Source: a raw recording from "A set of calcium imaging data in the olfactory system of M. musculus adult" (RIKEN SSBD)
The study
In vivo two-photon GCaMP imaging at several levels of the adult mouse olfactory system, comparing activity under different nasal airflow and with odors at several dilutions.

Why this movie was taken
It is one of a series with ethyl hexanoate/benzaldehyde mixtures under periodic or continuous airflow, not selected for its content. Here the mixture is 'EHXbz' 1:10000 (read from the file label; proportions unknown) with periodic airflow, one artificial sniff per 0.6 s (inferred). The signal is attributed to mitral/tufted cells, probably dendrites in glomeruli (inferred); GCaMP variant not recorded. Both panels show the same 509 x 24 µm strip, 0.66 µm per pixel, enlarged 3x. Top: fluorescence in gray, fixed contrast, lightly smoothed. Bottom: dF/F against the mean of 41-46 s, 4 µm blur: black no change, red +30%, yellow +80%, white +150% or more, blue -25%, cyan -50%. There are 188 frames, 0.106 s apart, each the mean of 3 scans, covering 41.0 to 60.8 s of a 315 s recording. Stimulus times are not recorded; the first of six presentations is estimated at about 48 s from other sampled trials. No motion or bleaching correction; detector offset not subtracted.

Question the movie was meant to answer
Does fluorescence along the strip change around the estimated odor time or with the sniff cycle, and if so where, when and in which direction?

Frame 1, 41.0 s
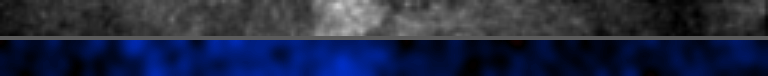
Mitral and tufted cells, the output neurons of the olfactory bulb, have not yet met odor here, before its estimated time, and their whole strip sits below its own pre-odor average. Each of these cells typically sends its apical dendrite into one glomerulus, where axons from sensory neurons sharing one odorant receptor release glutamate onto it. Depolarization admits calcium and GCaMP brightens, while periglomerular and short-axon cells feed back inhibition. Nasal airflow drives this circuit in two ways: it delivers odorant, and in other work odor-free air movement also activates sensory neurons in time with the sniff, at least partly by mechanosensation (PMC7378796), so output cells can follow the sniff even in clean air. The experiment asks whether a dilute ethyl hexanoate/benzaldehyde mixture adds to, reshapes or suppresses activity paced by an artificial sniff every 0.6 s.

The brightest patch, about 55 µm across, is probably a glomerular tuft rich in GCaMP-filled dendrites; its resting brightness reflects labelling density as well as calcium, so it need not be the most active. That patch and the roughly 130 µm of neuropil on one side of it are about 10–13% below baseline, while the other side is only about 5% below. This could be a trough in sniff-coupled or spontaneous calcium, but a small focus shift could also dim it, and one frame cannot decide.

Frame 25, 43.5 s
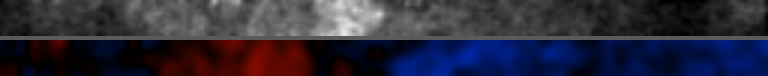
The output-cell dendrites are already rising and falling rhythmically before any estimated odor, and neighbouring territories take turns within each cycle. About 65 µm of neuropil beside the bright tuft, the early flank, rises first and alone at 41.1 s. The neuropil beyond it and the tuft follow at 41.2–41.3 s, the opposite side peaks at 41.3–41.4 s when the flank has already fallen below baseline, and everything is low by 41.6 s. The order then repeats: by 41.8 s the flank, the neuropil beyond and the tuft are up again while the opposite side lags, and at 43.5 s the flank is up while the opposite side is down. Territories swing by roughly 10–20% either way, on a period close to 0.6 s, pointing to sniff-paced calcium probably driven by mechanosensitive sensory input.

The phase changes abruptly at the tuft's edges, as expected if each glomerulus has its own timing, set perhaps by input latency and periglomerular inhibition. This makes a uniform focus shift an unlikely cause of the earlier dimming, though pulsatile tissue motion could contribute. The far end of the strip, beyond these territories, cycles little but stays about 10% up through 42.2 s while the rest dips, so it may have its own slower or spontaneous activity. Odor-evoked change must therefore be judged against this rhythm, not against single frames.

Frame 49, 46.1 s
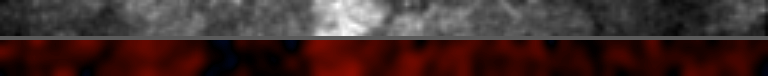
The output-cell dendrites keep cycling with the assumed 0.6 s sniff, and the order within each cycle is consistent. The early flank leads (43.5, 44.1 and 44.7 s), and the neuropil beyond it and the bright tuft join about 0.1 s later (44.8 s). Then the tuft and the opposite side are up while the flank falls below baseline (44.4 s). The opposite side stays up longest (45.7 s) before nearly everything dips, the tuft most, by about 16–18% (45.2 s). On average the neuropil beyond lags the flank by roughly 70 ms, the tuft by 0.1 s and the opposite side by 0.16–0.17 s.

Such staggering could come from differing sensory-input latency, plus periglomerular inhibition cutting the early response short; pulsatile tissue motion remains possible. The broad rise at 46.1 s is no stronger than earlier peaks and fits this sequence as the lead passes to the later side, so it is no sign of odor.

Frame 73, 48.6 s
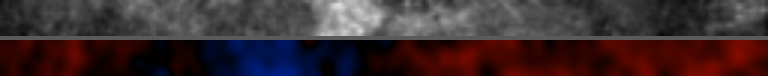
Sniff-locked cycling of the output-cell dendrites continues past the estimated odor onset near 48 s, with no clear odor-evoked rise or lasting suppression by 48.6 s. The early flank, about 65 µm wide, still rises first, alone at 46.5 s. The neuropil beyond it and, weakly, the tuft are up with it at 47.8 s, and the side across the tuft peaks later (47.4 and 48.6 s).

The far end beyond that neuropil behaves differently: it reaches about +14% at 46.2–46.3 s and is still up when all else has dipped at 46.4 s, then rises only weakly with the late side at 47.4 and 48.5 s. Its activity is therefore variable and only loosely coupled to the sniff. A mosaic of territories near glomerular size, rather than a wave crossing the strip, fits separate sensory inputs with different latencies, and makes simple tissue motion less likely.

The strip-wide dip at 48.2 s takes the tuft down about 20%, as at 47.0 s, and by 48.4 s the tuft is above baseline again before it starts its next fall at 48.6 s. The tuft's crests have slipped from about +14% at the start to about +6%, before any odor response; bleaching, slow drift or weakening input could each cause that.

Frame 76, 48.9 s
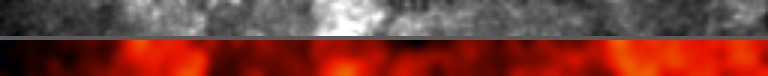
The output neurons now give their first response well above the sniff rhythm, probably because the first odor-laden sniff has reached the epithelium. After the usual trough, with the tuft about 17% down at 48.8 s and no deeper than before, GCaMP jumps within about 0.1 s. It averages roughly +25–35%, and locally about +40%, in three territories: the neuropil just beyond the early flank, the tuft, and the outer 100 µm of the late side. Earlier peaks were at most about 18%.

The rise is patchy and sharply bounded. The middle of the late side has gained less so far (+17%), the far end is just above baseline, and the early flank is at +13%, no more than its ordinary sniff peak. That fits glomeruli that differ in sensitivity to the mixture or in response latency, and argues against a focus shift. At this point in the cycle the whole late side is normally still in its trough, so its rise begins early, especially in the outer part, as expected if strong sensory input depolarizes its dendrites sooner. The 48.2 s trough therefore looks like ordinary cycling, not odor inhibition. One frame cannot show whether the response persists.

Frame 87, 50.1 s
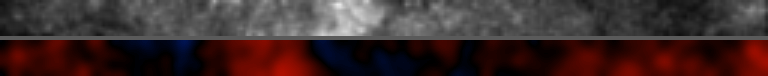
The output neurons now surge twice, about 0.6 s apart. In the late side, both its middle and its outer part reach about +65–75% at 49.2 s, fall steeply by 49.4–49.5 s, peak again at 49.7 s at about +50–60%, and by 50.1 s are near baseline, below the trough one cycle earlier. The spacing fits odor strengthening two successive sniffs. It is not proof, because the same field also surges twice at these times in a recording with continuous airflow, where the 0.6 s rhythm is absent; pulsed odor delivery could set the spacing. Fading delivery, receptor adaptation or growing inhibition could explain the decline.

The territories respond in turn, much as in clean air. The neuropil beyond the early flank peaks first and is already fading at 49.2 s, the tuft reaches about +45% at 49.1 s, the late side follows, and the far end peaks about 0.1 s later still at nearly +40%. Latency as well as sensitivity therefore separates them.

The early flank scarcely joins in: it rises to its usual +13–15% at 49.5–49.6 and 50.1 s and dips about 10% after each surge, no further than in clean air. That suggests an input insensitive to the mixture, and gives no sign of added lateral inhibition. Its sharp border with the tuft argues against shared motion.

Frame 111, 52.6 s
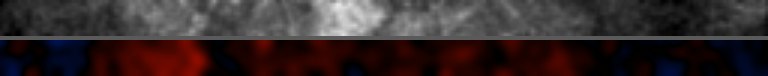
The output neurons have lost their strong odor surges and returned to the sniff rhythm, except that the far end gives a separate late burst. It climbs alone to about +20% at 51.1 s and is still up at 51.2 s, when every other territory has dipped, and is back at baseline by 51.3 s. Standing outside the usual order, and resembling its smaller clean-air bursts, this is probably spontaneous activity in its own glomerulus, though a delayed odor effect is possible. Elsewhere no peak exceeds about 15%. The clean-air order survives: the early flank leads (50.1 s), it and the neuropil beyond share a peak (51.4 s), that neuropil outlasts it (52.6 s), and the late side peaks last (51.0 s).

The tuft differs. It falls about 24% at 50.6 s and 25% at 51.8 s, against 15–20% before the response, and its crests stay at or below baseline, only −9% at 50.9 s, while the late side recovers. By 52.6 s it is slightly above baseline. This suggests post-odor suppression that is easing, probably from periglomerular inhibition or adapted sensory input. Partial recovery argues against bleaching as the whole cause; the strip-wide troughs leave some pulsatile motion possible.

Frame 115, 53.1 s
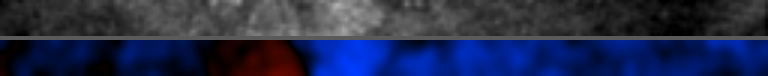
The output neurons run through most of one clean-air-like sniff cycle, and its order can be read directly. The early flank falls first, dropping below baseline at 52.8 s while the late side still peaks. The tuft follows at 52.9 s, then the late side, so nearly the whole strip is down at 53.0 s. About 0.1 s later the early flank alone rebounds to roughly +5–10%, ending sharply at a curved border with the tuft, as expected of a separate glomerulus.

Leading both down and up, the flank looks phase-advanced. Its apparent antiphase therefore needs no inhibition from neighbours; early sensory input, perhaps cut short by local feedback, would suffice.

The tuft bottoms near −20%, shallower than at 51.8 s and close to its deepest pre-odor troughs, so post-odor suppression is easing, although its crest in this cycle, about +4%, is still lower than before odor. Since baseline averages whole cycles, troughs below it are partly ordinary calcium decay. The shared dimming at 53.0 s could include some motion.

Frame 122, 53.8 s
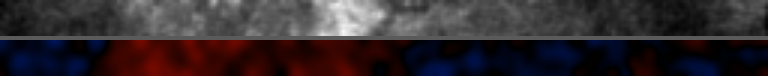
The output neurons complete another sniff-paced cycle and start the next, with no renewed odor response. The early flank's rise spreads by 53.2 s to the neuropil beyond it, both near +13%, while the tuft recovers almost to baseline. At 53.3 s the flank has already dropped back, that neuropil is still up, and the tuft and outer late side crest. Everything is low by 53.6 s, then the flank leads alone at 53.7 s, joined by the neuropil and tuft at 53.8 s. This repeated order supports territory-specific input timing, with the flank's activity early and brief.

The tuft now crests only about 5% above baseline and troughs near −20%. Averaged over the cycle it remains about 8% below its pre-odor level, and a few percent below its last pre-odor cycles, while the surrounding territories are within about 3% of theirs. Its swing is therefore nearly normal but sits on a lower level, as lasting inhibition, reduced input or slow drift could each produce.

The tuft's fall from peak to trough takes only 0.2–0.3 s, quick for many GCaMP variants, so pulsatile motion may deepen the shared trough. It cannot easily produce the staggered order.

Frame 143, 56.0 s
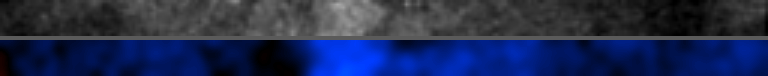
The output neurons keep cycling with the assumed 0.6 s sniff over about three and a half more cycles, and no new odor response appears. Folded onto that period, the cycles repeat. The early flank and the neuropil beyond it are raised at 53.8, 55.0 and 55.6 s. The late side peaks at 54.6 s, near +10%. At 54.1 and 55.3 s the flank and tuft have already fallen about 12–16% while the late side is still near baseline.

The trough at 56.0 s reverses that contrast: the late side has now fallen too, and the flank beside the tuft, already starting its next rise, is nearest baseline. This supports territory-specific sensory timing, since one shared tissue displacement would not easily swap which side is dim.

The tuft's troughs, roughly −20 to −25%, are slightly deeper than those before odor, and its crests reach only a few percent above baseline. Its average stays about 8% below the pre-odor level without falling further, which fits a persistent small reduction better than continuous bleaching, but one site cannot show why.

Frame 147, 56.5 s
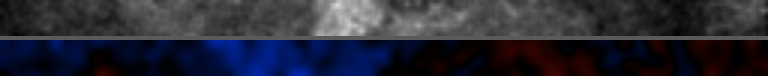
The output neurons pass through almost one full sniff cycle at about their clean-air strength, so there is still no second odor response. From the trough at 56.0 s, when the early flank had already begun to climb, the flank and the neuropil beyond it reach roughly +10% within about 0.1 s, stopping sharply at the tuft and at the far end. At 56.2 s the tuft crests and the late side joins, just as the flank fades. By 56.4 s the flank is below baseline while the late side peaks, and by 56.5 s the tuft has followed it down.

The flank thus leads the neuropil by less than one sampling step, and its activity is briefer. This suggests that its sensory input arrives slightly earlier and ends sooner, or is cut short by stronger local inhibition.

The far end barely reaches baseline in this cycle, although it sometimes rises with the late side, so its sniff coupling is probably weak or variable. The tuft's crest of about +11% is its highest since the odor response, but in one cycle only, so it does not show that its lower average level has recovered.

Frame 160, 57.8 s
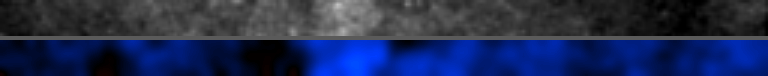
The output neurons run through two more sniff-paced cycles with no second odor response. After the late side's peak at 56.4 s, the early flank rebounds alone at 56.7 s to about +7%, again ending sharply at the tuft, which is then down about 20%. By 56.9 s the flank is already back at baseline, while the neuropil beyond it, the late side and, weakly, the tuft are up. The next cycle repeats this order: the flank leads alone at 57.3 s, the neuropil joins at 57.4 s, the late side outlasts them at 57.6 s, and almost everything is down at 57.8 s. This again fits an early, brief input to the flank.

The far end, low at 56.5 s, is slightly above baseline at 57.1 s when every other territory is falling. The excess is only about 3%, in keeping with a weak and variable rhythm.

The tuft's troughs, 19–23% deep, are still at or slightly below the pre-odor range, and its crests reach only 1–2%, long after the odor response. The reduction is too steady to be single deep troughs, but bleaching, drift and pulsatile motion are not excluded as contributors.

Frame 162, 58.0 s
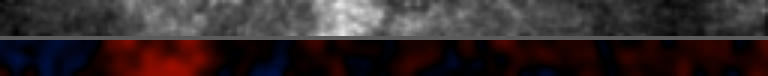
The output neurons begin another sniff-paced cycle at clean-air strength, with no second odor response. From the trough at 57.8 s, the early flank and the neuropil beyond it reach about +10% by 57.9 s, ending sharply at the tuft and the far end. By 58.0 s the flank is back at baseline, while the neuropil beyond stays up and the late side edges above baseline. The unequal durations again suggest that input to the flank ends sooner, or that local inhibition cuts it short.

The tuft also climbs steeply, from about −22% at 57.8 s to −5% by 57.9 s, and is near baseline at 58.0 s. It does not start with the flank: at 57.8 s the flank had already recovered almost to baseline while the tuft was at its lowest. The late side climbs more slowly.

The flank's fall within about 0.1 s is fast for GCaMP decay, so pulsatile motion may sharpen it, though the neighbouring neuropil does not fall with it.

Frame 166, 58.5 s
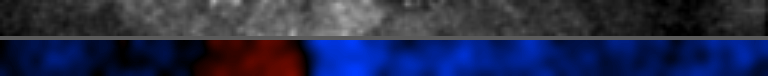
The output neurons finish this sniff-paced cycle and begin another, still without a second odor response. The early flank falls first, about 6% below baseline at 58.2 s while the late side peaks at a similar amount above it. The tuft drops next at 58.3 s, having barely exceeded baseline in this cycle, and nearly the whole strip is down by 58.4 s. The flank alone then swings to roughly +10% by 58.5 s, while the tuft stays about 20% down and the late side remains low.

This frame falls slightly earlier in the assumed 0.6 s cycle than 57.9 s, when the neuropil beyond the flank was already up and the tuft was recovering. The flank therefore leads both, its neuropil neighbour by less than about 0.1 s. Earlier sensory input to the flank's own glomerulus is the likely cause. A shared focus shift could deepen the 58.4 s trough, but not easily raise the flank alone up to a sharp border.

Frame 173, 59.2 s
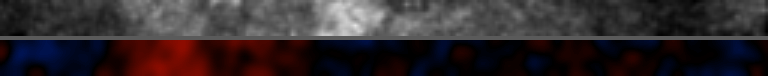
The output neurons complete one more sniff-paced cycle and start another at clean-air strength, again with no second odor response. The neuropil beyond the early flank rises to about +14% by 58.6 s, when the flank has passed to about +8% and the tuft returns to baseline. The flank has faded by 58.7 s, just as the late side rises, and is about 10% down at 58.8 s while the late side and neuropil stay up. Nearly everything is low at 59.0 s, the tuft by about 23%; then the flank leads again.

Because six frames slightly outlast the assumed sniff, the next cycle is sampled about 0.04 s later in phase. At 59.1 s the neuropil is above baseline and the tuft is recovering, whereas at 58.5 s both were still below it, the tuft near its lowest; by 59.2 s the flank is already waning. This supports a lead of under 0.1 s over the neuropil, plausibly from differing sensory-input latency, though cycle-to-cycle variation could contribute. The tuft's weak crest, about +3%, is typical of its cycles since the odor response and below its pre-odor crests.

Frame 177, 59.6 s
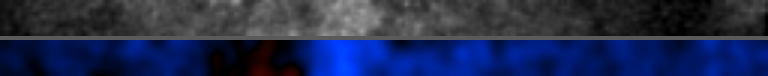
The output neurons complete another sniff-paced cycle at clean-air strength, with no second odor response. The early flank drops first, slipping just below baseline by 59.3 s and about 9% below it by 59.4 s. At 59.3 s the neuropil beyond it is near +9%, the late side is rising and the tuft barely exceeds baseline. The tuft falls by 59.4 s, as the neuropil fades and the late side lingers; by 59.5 s the whole strip is low.

At 59.6 s the flank alone climbs back to baseline, while the tuft bottoms near −21% and the late side is still dimming. Opposite changes on either side of a sharp border are hard to get from a shared focus shift, and fit sensory input reaching the flank's glomerulus first. At the matching 59.0 s sample, slightly earlier in phase, nearly everything was low, so the flank's rise has probably just begun here. The tuft's trough matches recent ones, giving no sign that its suppression is deepening again.

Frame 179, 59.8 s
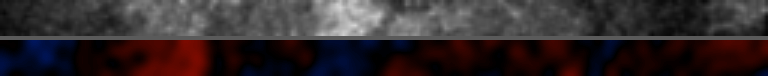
The output neurons carry on into this sniff-paced cycle at clean-air strength, with no second odor response. The flank's slight lead at 59.6 s becomes a shared rise at 59.7 s, when it and the neuropil beyond it both reach about +11% while the late side is still slightly low. By 59.8 s the flank is back near baseline, but the neuropil stays up to a sharp curved border with it, and the late side has climbed to about +3%. Two neighbours that rise nearly together but part within 0.1 s are probably separate glomeruli, with input to the flank ending sooner or being curtailed by local inhibition.

The tuft regains most of its roughly 20% deficit by 59.7 s, then levels off just below baseline. Its crests since the odor response have mostly been within a few percent of baseline, against +6 to +15% before it. Lasting inhibition, reduced sensory input, slow drift or bleaching could explain this, and its true crest may fall between samples.

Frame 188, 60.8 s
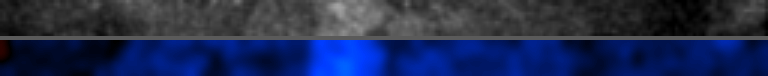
The output neurons run through almost two more sniff-paced cycles at clean-air strength and end in a trough, with no second odor response. The early flank is already about 11% down at 60.1 s while the late side holds near baseline. The whole strip is low by 60.2 s, and the flank alone rebounds at 60.3 s up to its sharp border with the tuft. By 60.5 s the flank has faded while the neuropil beyond it and the late side are up, and by 60.7–60.8 s nearly everything is low again. Troughs at 60.2 and 60.8 s fit the assumed 0.6 s sniff.

The tuft just exceeds baseline at 60.5 s, then falls about 24% by 60.8 s, as deep as at 51.8 s. It has kept cycling about a lower mean, some 9% below its pre-odor level and 5% below its last pre-odor cycles, since the odor response. The step came with that response and did not grow afterwards, and the same tuft steps down in two other recordings of this field, so a lasting odor-related reduction is probable; its cause is not shown.

Overall, sniffing, probably through mechanosensitive input, paces staggered glomerulus-sized territories throughout: under continuous airflow the same field loses the 0.6 s rhythm. The clearest odor effect is the brief surge at 48.9–50.0 s.

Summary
Mitral and tufted cells probably receive glutamate from sensory axons in glomeruli, and GCaMP reports the resulting dendritic calcium. From 41.0 s, before the estimated odor, most of their dendrites cycle by about 10–20% either way at 0.6 s, the assumed sniff. In other work, odor-free air movement drives sensory neurons at least partly by mechanosensation (PMC7378796), which probably explains this. The early flank leads, the neuropil beyond it follows by about 70 ms, the bright tuft by 0.1 s and the late side by 0.16–0.17 s. Sharp borders between territories about 55–65 µm wide suggest separate glomeruli with different input latency or local inhibition. The roughly 250 µm late side moves as one in clean air, and the far end cycles weakly, with isolated bursts at 42.2, 46.2 and 51.1 s.

At 48.9 s several territories jump to +25–35%. The late side reaches +65–75% at 49.2 s and peaks again at 49.7 s at about +50–60%; the tuft reaches about +45% and the far end nearly +40%. By 50.1 s the surge is over. Clean-air-like cycling continues to 60.8 s, with no second response, but the tuft cycles about a lower mean. Its troughs are 19–25% deep, against 14–20% before odor, and its crests are mostly within a few percent of baseline.

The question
Largely answered. Fluorescence changes with the sniff cycle, in opposite directions in different places: at 58.5 s the flank is up while the tuft and late side are down, whereas at 60.8 s nearly everything is low. The same field under continuous airflow loses this 0.6 s rhythm, so airflow pulses, not heartbeat, pace it; sideways tissue movement is far too small to explain it, though axial movement is uncorrected. Around the estimated odor time fluorescence rises briefly, at 48.9–50.0 s, in the neuropil beyond the flank, the tuft, the late side and, last, the far end, but not above its normal cycle in the flank. Two other recordings of this field, one with continuous airflow, show a similar surge at the same time, so an odor response is very probable. The tuft then stays about 9% below its pre-odor mean, 5% below its last pre-odor cycles, and steps down in both other recordings; a lasting reduction is probable, but inhibition, weaker input and drift are not separated. Odor and sniff times are unrecorded, and mechanosensitive pacing remains inferred.

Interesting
1. The late side, above all its outer part, starts to rise at 48.9 s, when it is normally still in its trough, yet its peak is not clearly advanced. Its outer part also outruns its middle in two other recordings of this field, even under continuous airflow. This fits a shorter odor latency in the outer part rather than a shift of sniff phase. Confidence is moderate for the early onset, low for the cause. Test: record odor and airflow, scan faster, and compare onset and peak across dilutions.

2. The early flank keeps its normal rhythm through the odor surge, dipping about 10% as it does in clean air, and it stays flat under continuous airflow while its neighbours surge. Its receptor is probably insensitive to the mixture; nothing here requires inhibition from neighbours. Confidence is moderate for weak responsiveness, low for inhibition. Test: present each odorant alone and at higher concentration, image sensory axons, and block GABA receptors locally.

3. The response has two peaks about 0.6 s apart, but so does the response under continuous airflow. Two odor-laden sniffs, pulsed odor delivery or a circuit rebound could each produce the pair, and brief delivery could simply end it. Confidence is high that it is brief, low on the cause. Test: measure odor with a photoionization detector, vary pulse length and timing against the sniff, and image sensory axons and output cells together.

